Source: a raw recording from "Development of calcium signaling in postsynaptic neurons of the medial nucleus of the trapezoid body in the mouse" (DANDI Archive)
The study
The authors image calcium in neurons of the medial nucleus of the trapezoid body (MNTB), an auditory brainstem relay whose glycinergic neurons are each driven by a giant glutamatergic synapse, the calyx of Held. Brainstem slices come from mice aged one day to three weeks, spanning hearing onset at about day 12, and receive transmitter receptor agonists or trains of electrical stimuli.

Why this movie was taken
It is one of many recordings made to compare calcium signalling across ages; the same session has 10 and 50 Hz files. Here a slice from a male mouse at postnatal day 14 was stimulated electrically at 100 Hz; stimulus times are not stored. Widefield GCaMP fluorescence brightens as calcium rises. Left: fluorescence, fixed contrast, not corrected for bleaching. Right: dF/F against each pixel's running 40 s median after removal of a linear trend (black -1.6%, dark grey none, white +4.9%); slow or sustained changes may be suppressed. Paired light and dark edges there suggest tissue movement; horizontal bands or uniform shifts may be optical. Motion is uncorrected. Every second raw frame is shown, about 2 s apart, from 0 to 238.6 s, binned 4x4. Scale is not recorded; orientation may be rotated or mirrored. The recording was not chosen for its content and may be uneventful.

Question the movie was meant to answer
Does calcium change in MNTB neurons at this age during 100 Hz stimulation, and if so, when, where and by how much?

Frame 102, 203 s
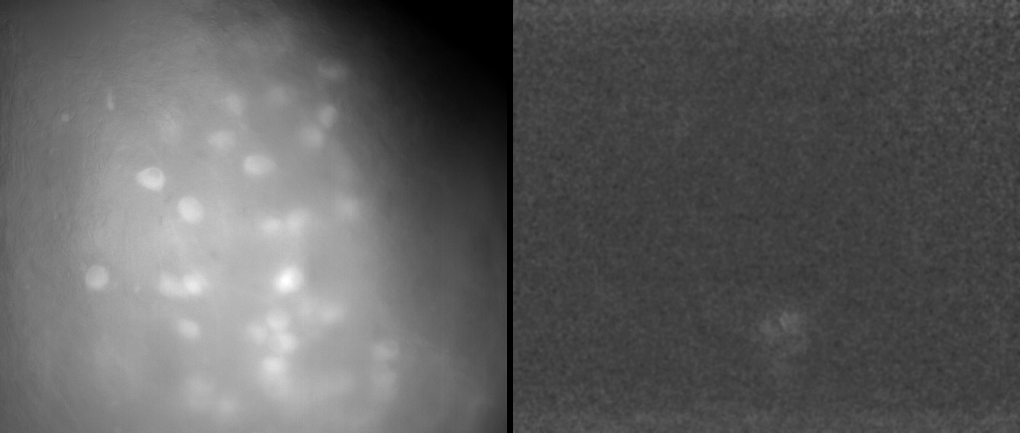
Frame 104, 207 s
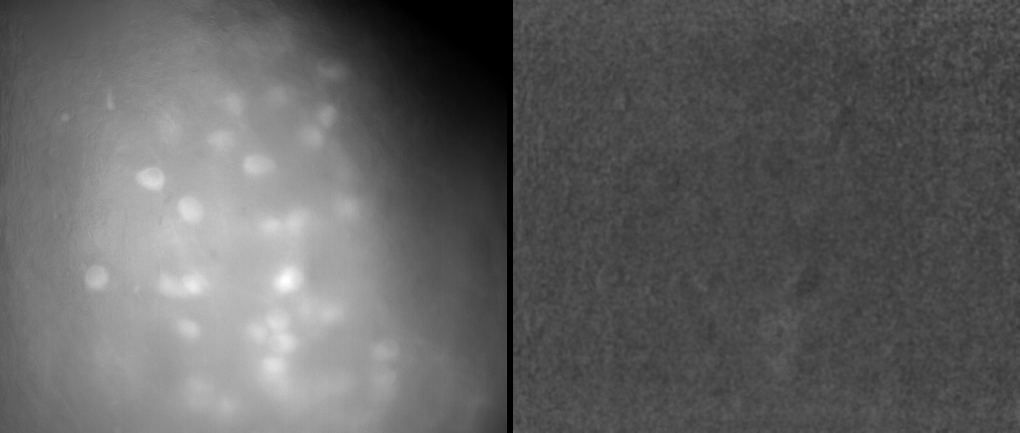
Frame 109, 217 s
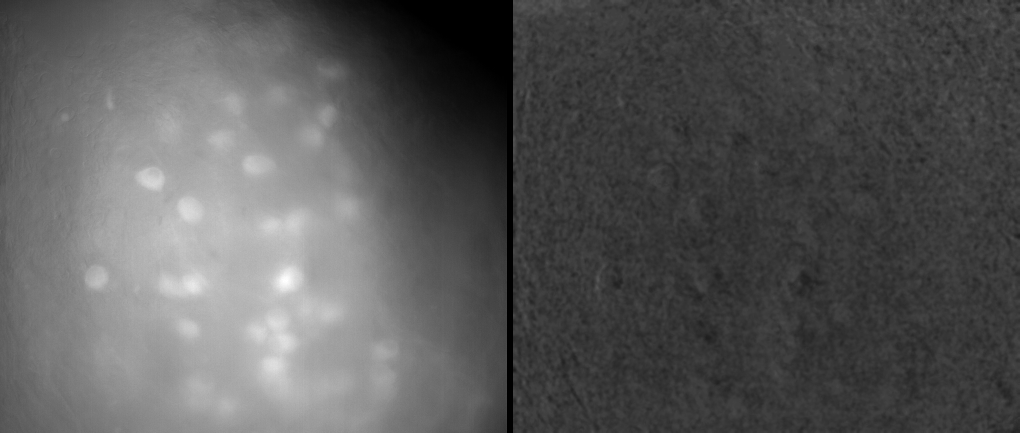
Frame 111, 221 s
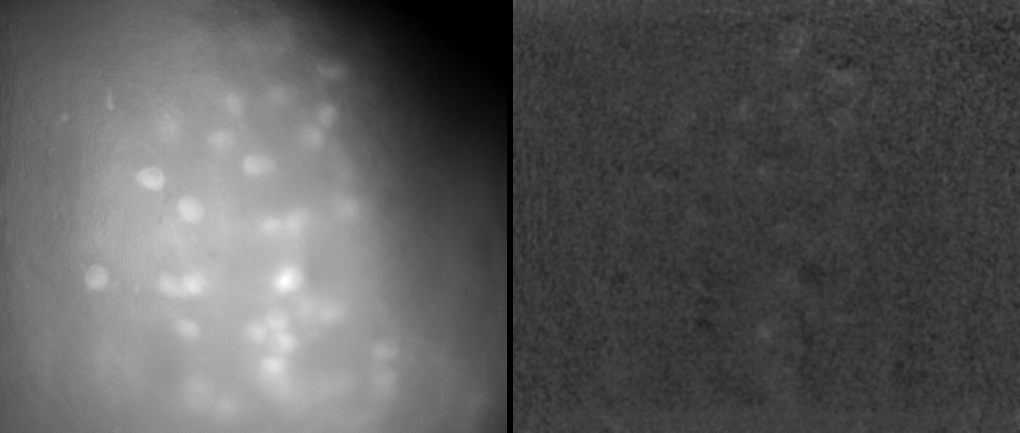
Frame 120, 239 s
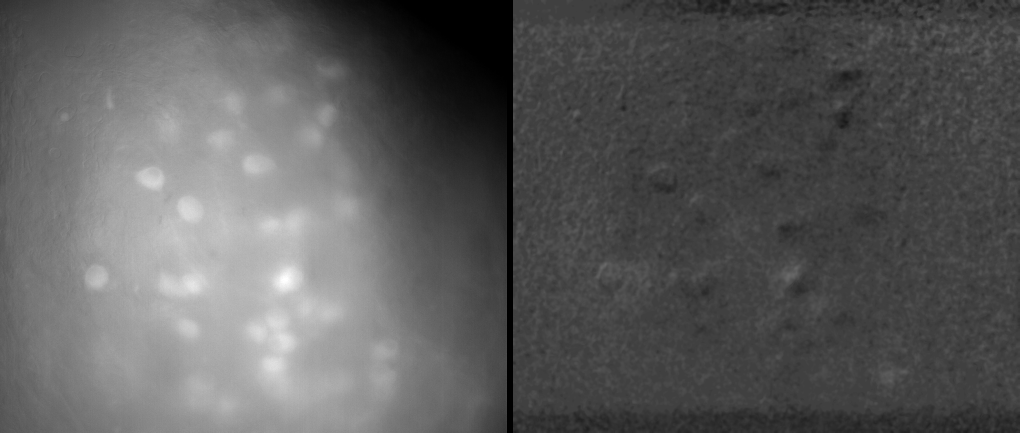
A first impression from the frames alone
Broad patch switches on within about 4 s and stays bright, sparing neighbouring somata. Seen: the patch is faint at 223 s, clear at 225 s and peaks at 227 s at about 1.8% dF/F. It is about one and a half times as wide as a soma, has no dark partner, and raw fluorescence stays about 1.5% up to the end. This is the sharpest local onset in the movie. The adjacent labelled somata do not rise and the tissue moves little during the onset. Inference: the source could be an out-of-focus neuron, a dendritic or calyx-sized neuropil domain, or a glial territory if glia express GCaMP. A fast rise that is then held is unlike one burst cleared by pumps. A single P14 element switching to high calcium outside any apparent shared drive is not explained by the background.

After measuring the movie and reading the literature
A blurred spot switches on, as somata did
In one hearing-age mouse brainstem slice, a blurry soma-sized spot brightens within about five seconds and stays bright for the 14 seconds left in the clip, and it comes after 20 of 32 blindly picked bright cells or blobs in the same field had each made a one-way rise, at scattered times.

What cannot be settled comes first. There is no viability dye, red-channel movie, z-stack or stimulus time here, so that the brightening is calcium, which cell makes it, and why, are inferences.

The patch itself is real. It climbs from about +0.3% at 221 s to +1.9% at 229 s, with noise of 0.11%, and is undiminished when the clip ends about 14 s after 225 s. The step survives other choices of surround, and no surround at all. Its fading in the right panel comes from the running baseline. It is about 1.5 times as wide as a soma and adds light with no dark ring.

It is not the lone event the first reader proposed. Blobs picked without regard to steps were tested: 20 of 32 rise by more than 1% and 2 fall by as much; at 1.5% the counts are 18 and 0. Rises are spread from about 26 to 214 s. The neighbours said to be spared had already risen, at about 29, 56 and 95 s. In 10 of 10 rising somata tested, contrast grew 1.4- to 2.1-fold with no change of width beyond 0.3 px, which argues against cells drifting into focus.

The simplest reading of the patch is a neuron out of the focal plane doing the same thing late. Its net light is within the broad range for somata. Against this, it rises in 5 s, faster than most somata, and resembles hazy patches that step together at 122 s. Those coincide with a field-level jump and an opposite change in one in-focus soma, so they may be partly optical. A neuropil domain remains a fair rival.

The first reader was right that this is unlike one cleared burst. In rec_16244171, evoked transients keep 23% or less 12 s after the peak in 5 of 5 somata; the patch keeps all of its rise. That movie also has one soma that answers the train and later makes its own held rise. But the field-wide pattern is not repeated: in none of five other movies do rises outnumber falls.

The nearest known result opened is PMC11232372: injured neurons in acute cortical slices are tonically bright and unresponsive. Stress of this slice is therefore a leading but untested cause. What may be new is only the cell-by-cell timing, in one slice. The source paper, as far as read, averages 8-12 in-focus cells and does not report it. The practical point is that baselines in this recording move cell by cell.

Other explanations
Local dendritic or axonal neuropil domain of glycinergic cells: about 20%; the 5 s onset and likeness to the 122 s hazy patches favour it; untested. Glia: about 8%; GlyT2-Cre is used by the source as neuron-specific, glial expression unchecked. Focus shift: about 4%; against it, positive net flux, unchanged soma widths, texture sharpness stable at 221-231 s; for it, centre sharpness climbed from 0.886 to about 1.0 of mean in the first 50 s, which the rising somata themselves could cause, edge/contrast fell in all 10 somata, and at 120-124 s a field-level jump of about 1% with an opposite 0.6% fall in one in-focus soma may be an optical or mechanical jolt behind the 122 s patches. Direct response to the 5 s train: about 4%; times unknown. Debris or bubble: about 3%; fixed in place, no dark partner. Camera gain or display: about 1%.

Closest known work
Nearest opened: PMC11232372 (passages), acute P8-12 mouse cortical slices, GCaMP6s: injured 'GCaMP-filled' neurons are tonically bright and 0 of 39 responded to stimuli, and they increase with incubation. Same: sustained bright single neurons without evoked transients in an acute slice. Different: cortex, two-photon, hours, PI marker. What is left as new: the timing of entry, cell by cell within 4 min, in one MNTB slice; the passages read do not show onsets, but I did not read the whole paper. PMC13679670 (source, opened): same preparation, evoked responses only. PMC9313431 (not opened, abstract): delayed calcium deregulation after glutamate in cultured neurons. PMC4575167 (not opened, abstract): green-to-red GCaMP photoconversion; would not by itself raise green.

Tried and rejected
Camera gain as pixels bleach: step time and raw level uncorrelated (rho -0.01); same-level pixels do not step. Refocusing: widths unchanged in 10 of 10 somata. Selection of sites by eye: my first count (27 of 30) was hand-picked and included drift fits such as (278,95) and (181,50); replaced by the step-blind count. Flank choice. Travelling wave: row rho 0.30 (p 0.13), column -0.11 (p 0.60). First detector on other movies was motion-dominated, replaced by the blind count, still weak in the P7 files. Could processing produce it? The pictures are every second frame, 4x4 binned, 8-bit and gamma-coded. Binning cannot make a local held step; 2 s sampling limits onset times; 8-bit steps are averaged over the ROI; the running median makes the false fade and hid the slow soma rises. Same-row flank division could lend a step if flanks fell, but it persists with other flanks and none. Not run: full-rate unbinned file, tdTomato, z-stack. Searches without a direct precedent: checks.

